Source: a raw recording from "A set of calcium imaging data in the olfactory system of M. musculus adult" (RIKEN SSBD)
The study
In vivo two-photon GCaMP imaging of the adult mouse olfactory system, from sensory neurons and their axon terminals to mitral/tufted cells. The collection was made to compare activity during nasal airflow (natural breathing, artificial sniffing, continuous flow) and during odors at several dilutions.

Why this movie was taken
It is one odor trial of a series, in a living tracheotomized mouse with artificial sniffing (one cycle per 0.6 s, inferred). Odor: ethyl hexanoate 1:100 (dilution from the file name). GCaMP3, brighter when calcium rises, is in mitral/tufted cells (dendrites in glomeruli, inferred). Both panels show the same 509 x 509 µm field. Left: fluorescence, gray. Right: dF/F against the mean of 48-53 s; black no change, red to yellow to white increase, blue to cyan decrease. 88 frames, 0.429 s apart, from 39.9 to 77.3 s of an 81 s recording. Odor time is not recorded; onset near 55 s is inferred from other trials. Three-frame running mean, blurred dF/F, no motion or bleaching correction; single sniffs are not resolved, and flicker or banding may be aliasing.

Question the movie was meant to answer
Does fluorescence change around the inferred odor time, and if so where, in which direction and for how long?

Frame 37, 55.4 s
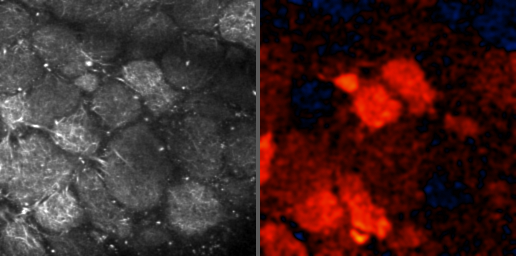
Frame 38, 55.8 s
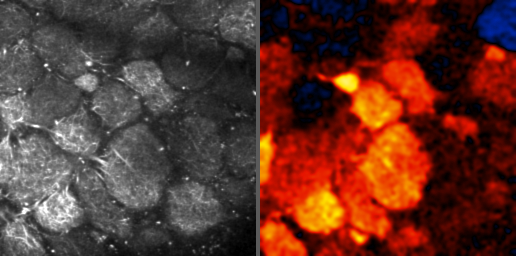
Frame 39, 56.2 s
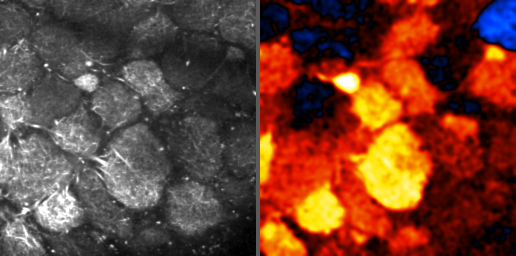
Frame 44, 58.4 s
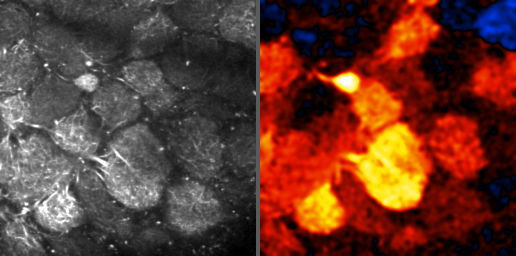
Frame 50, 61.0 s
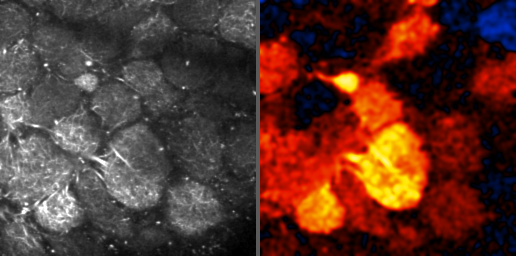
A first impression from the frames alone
A glomerulus already back at reference during the odor shows one of the deepest drops when the odor response collapses. Seen: the area rises strongly at 55.4-56.2 s, loses most of its rise by 58.4 s and is near reference by 61.0 s. At 67.4-68.3 s, when the other responders collapse, it falls to about 27% below reference, then is back near reference by about 70.4 s. It had almost no net excitation left to lose. Inference: its quiet period was probably an active balance, with continuing odor excitation cancelled by inhibition. Removing the excitation would expose the inhibition. Simple receptor adaptation to silence would predict little change at offset, unless airflow-driven input also fell.

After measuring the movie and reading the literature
A faded smell response leaves a dip afterwards
In one mouse, a smell-processing unit responded to an odor, settled back to its resting level while its neighbors stayed active, and then dipped briefly below rest when the neighbors' responses collapsed; this happened in all three trials, but the recordings do not show whether adaptation or hidden inhibition caused it.

No test that could decide the cause was possible here: there is no sensory-input signal, drug, blank or varied odor duration. What is seen is the time course; why it happens is untested.

The observation is right and repeatable in 3 of 3 trials. The elongated glomerulus right of the small bright wedge rises to +0.58 at 56.2 s, is at its pre-odor level from about 61 to 66.6 s while neighbors remain raised, falls to -0.36 at 68.3 s as they collapse, and is back by 70.4 s. The other trials dip to -0.38 and -0.39. The movie's own dF/F panel agrees with the reader's -27%. A lower-left glomerulus does the same, more slowly. In a census of the field, dips below -0.20 occur in 8 of 27 tiles that had returned to reference and 0 of 134 that stayed excited. But only two of eight returned patches dip; six small ones do not. All this is apparently one mouse and one odor.

It is not an obvious imaging fault. The field shifts by at most 0.4 pixel and other glomeruli rise in the same frames. The three-frame mean can smear a dip but not create one. Texture in the glomerulus does change at the dip (0.98 to 0.87), so a small focus contribution remains possible.

The first reader argued that adaptation should leave nothing to see at offset. That does not follow: adaptation that subtracts from a tonically active cell also predicts an undershoot. An adapting filter fitted before offset does predict a dip, but too shallow or too deep depending on the assumed drive. Decay and recovery speeds match in both glomeruli, but not in the first one's own lower lobe, nor in six other regions tested, so I no longer lean on this.

The better clue is the slow ripple, which fits aliased sniffing. In the quiet phase it is unchanged, whereas ripple in excited regions changes more; hidden excitation as large as the dip should have altered it by 0.015-0.07, against 0.005 measured. This speaks against sniff-locked excitation being cancelled, but not against tonic excitation.

I therefore favor subtractive adaptation, site unknown, at about 50%, with hidden circuit balance at about 33%. The two overlap if inhibitory feedback does the adapting.

The source paper could not be read. The nearest opened paper, PMC13066794, already reports post-odor suppression of odor-excited mitral/tufted glomeruli. What I did not find described is the brief dip in glomeruli already back at rest. Adapting calcium is matched by adapting glutamate in PMC8059884, while blockade reduces some glutamate adaptation in PMC8578712. Recording both signals across odor offset would decide it.

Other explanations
1. Hidden balance as proposed: odor excitation continues in E, is cancelled by bulb inhibition, and the inhibition outlasts it; about 33% (raised from 22%). For: timing and brevity of the dip; blocking multisynaptic transmission reduces adaptation of the glutamate signal (PMC8578712). Against: at the 0.04-0.19 ripple per unit dF/F of the ten excited ROIs in a check (SW lowest, SM highest), hidden excitation of 0.37 should change the ripple by about 0.015-0.07; E changes by 0.005 on average, at most 0.006 there. This assumes proportional scaling and sniff-locked drive; tonic drive is not excluded.
2. Fresh inhibition of E from off-excited neighbors; about 9%. For: TOP and RR rise as E falls. Against: E is back by 70.4 s while TOP is near its maximum, +0.54.
3. Airflow or pressure change at odor switching; about 5%. For: several tonic glomeruli dip slightly. Against: L, TR, RR and TOP rise. No airflow trace exists.
4. Focus, motion, bleaching, averaging or display artefact; about 3%. For: texture correlation in E drops at the dip. Against: shift <=0.4 px, opposite signs in the same frames, recovery in 2 s, 3 of 3 trials.
The proposer's statement that receptor adaptation predicts little change at offset holds only for adaptation that merely silences the odor response; subtractive adaptation with tonic activity predicts an undershoot (inference, illustrated).

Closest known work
Nearest: PMC13066794 (opened): two-photon GCaMP6f imaging of mitral/tufted glomeruli in awake mice; ON and OFF responses anticorrelated, including suppression of ON-responding glomeruli after odor. Same: odor-excited M/T glomeruli are suppressed after odor while others become active. Differs: awake, 5 s odor, population analysis, long-lasting OFF activity. Left as new in the passages read: glomeruli that return to rest during the odor and then dip briefly (2 here).
PMC8059884 (opened): glutamate and M/T calcium patterns highly correlated (r 0.87 anesthetized, 0.90 awake), suppression nearly always with glutamate suppression. Same: adapting responses. Differs: no such offset dip in the passages read.
PMC8578712 (opened): multisynaptic blockade reduces glutamate adaptation; supports a circuit share.
PMC4585128 (opened): habituation after 30 s odor attributed to the periphery; no offset dip in the passages read.
PMC4219419 (opened): tufted cells phasic then weaker tonic, no off responses in almost 1000 pairs; some mitral off responses.
PMC3578271 (opened): OFF and INHIBITED juxtaglomerular cells.
PMC3610170 (opened): offset responses can come from sniff bursts in awake mice; sniffing here is artificial (inferred).
PMC13116878 (opened): tonic, partly airflow-driven glomerular activity, the background a dip needs.

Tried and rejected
Motion, frame duplication, saturation, global brightness and texture/puncta checks: none explains the dip, though the texture drop is noted. Lateral inhibition by late risers: recovery mismatched. Fixed-gain drive: cannot undershoot. Step-drive adaptation model: over-predicts and fails for BL in two trials. Matched time constants as a general rule: rejected, absent in Eb and in six other ROIs. "Returning to reference predicts a dip": rejected as a rule, 2 of 8 patches, 15 of 27 tiles below -0.10. Ripple at 0.660 Hz gave an apparent E phase drift of 14-37 degrees, shared with TR and continuing after odor, so treated as clock error; the per-trial frequency in a check was chosen from pre and post windows including E, and fixed 0.664 Hz in a check gives the same E change. LM as phase reference was rejected because odor excites it.

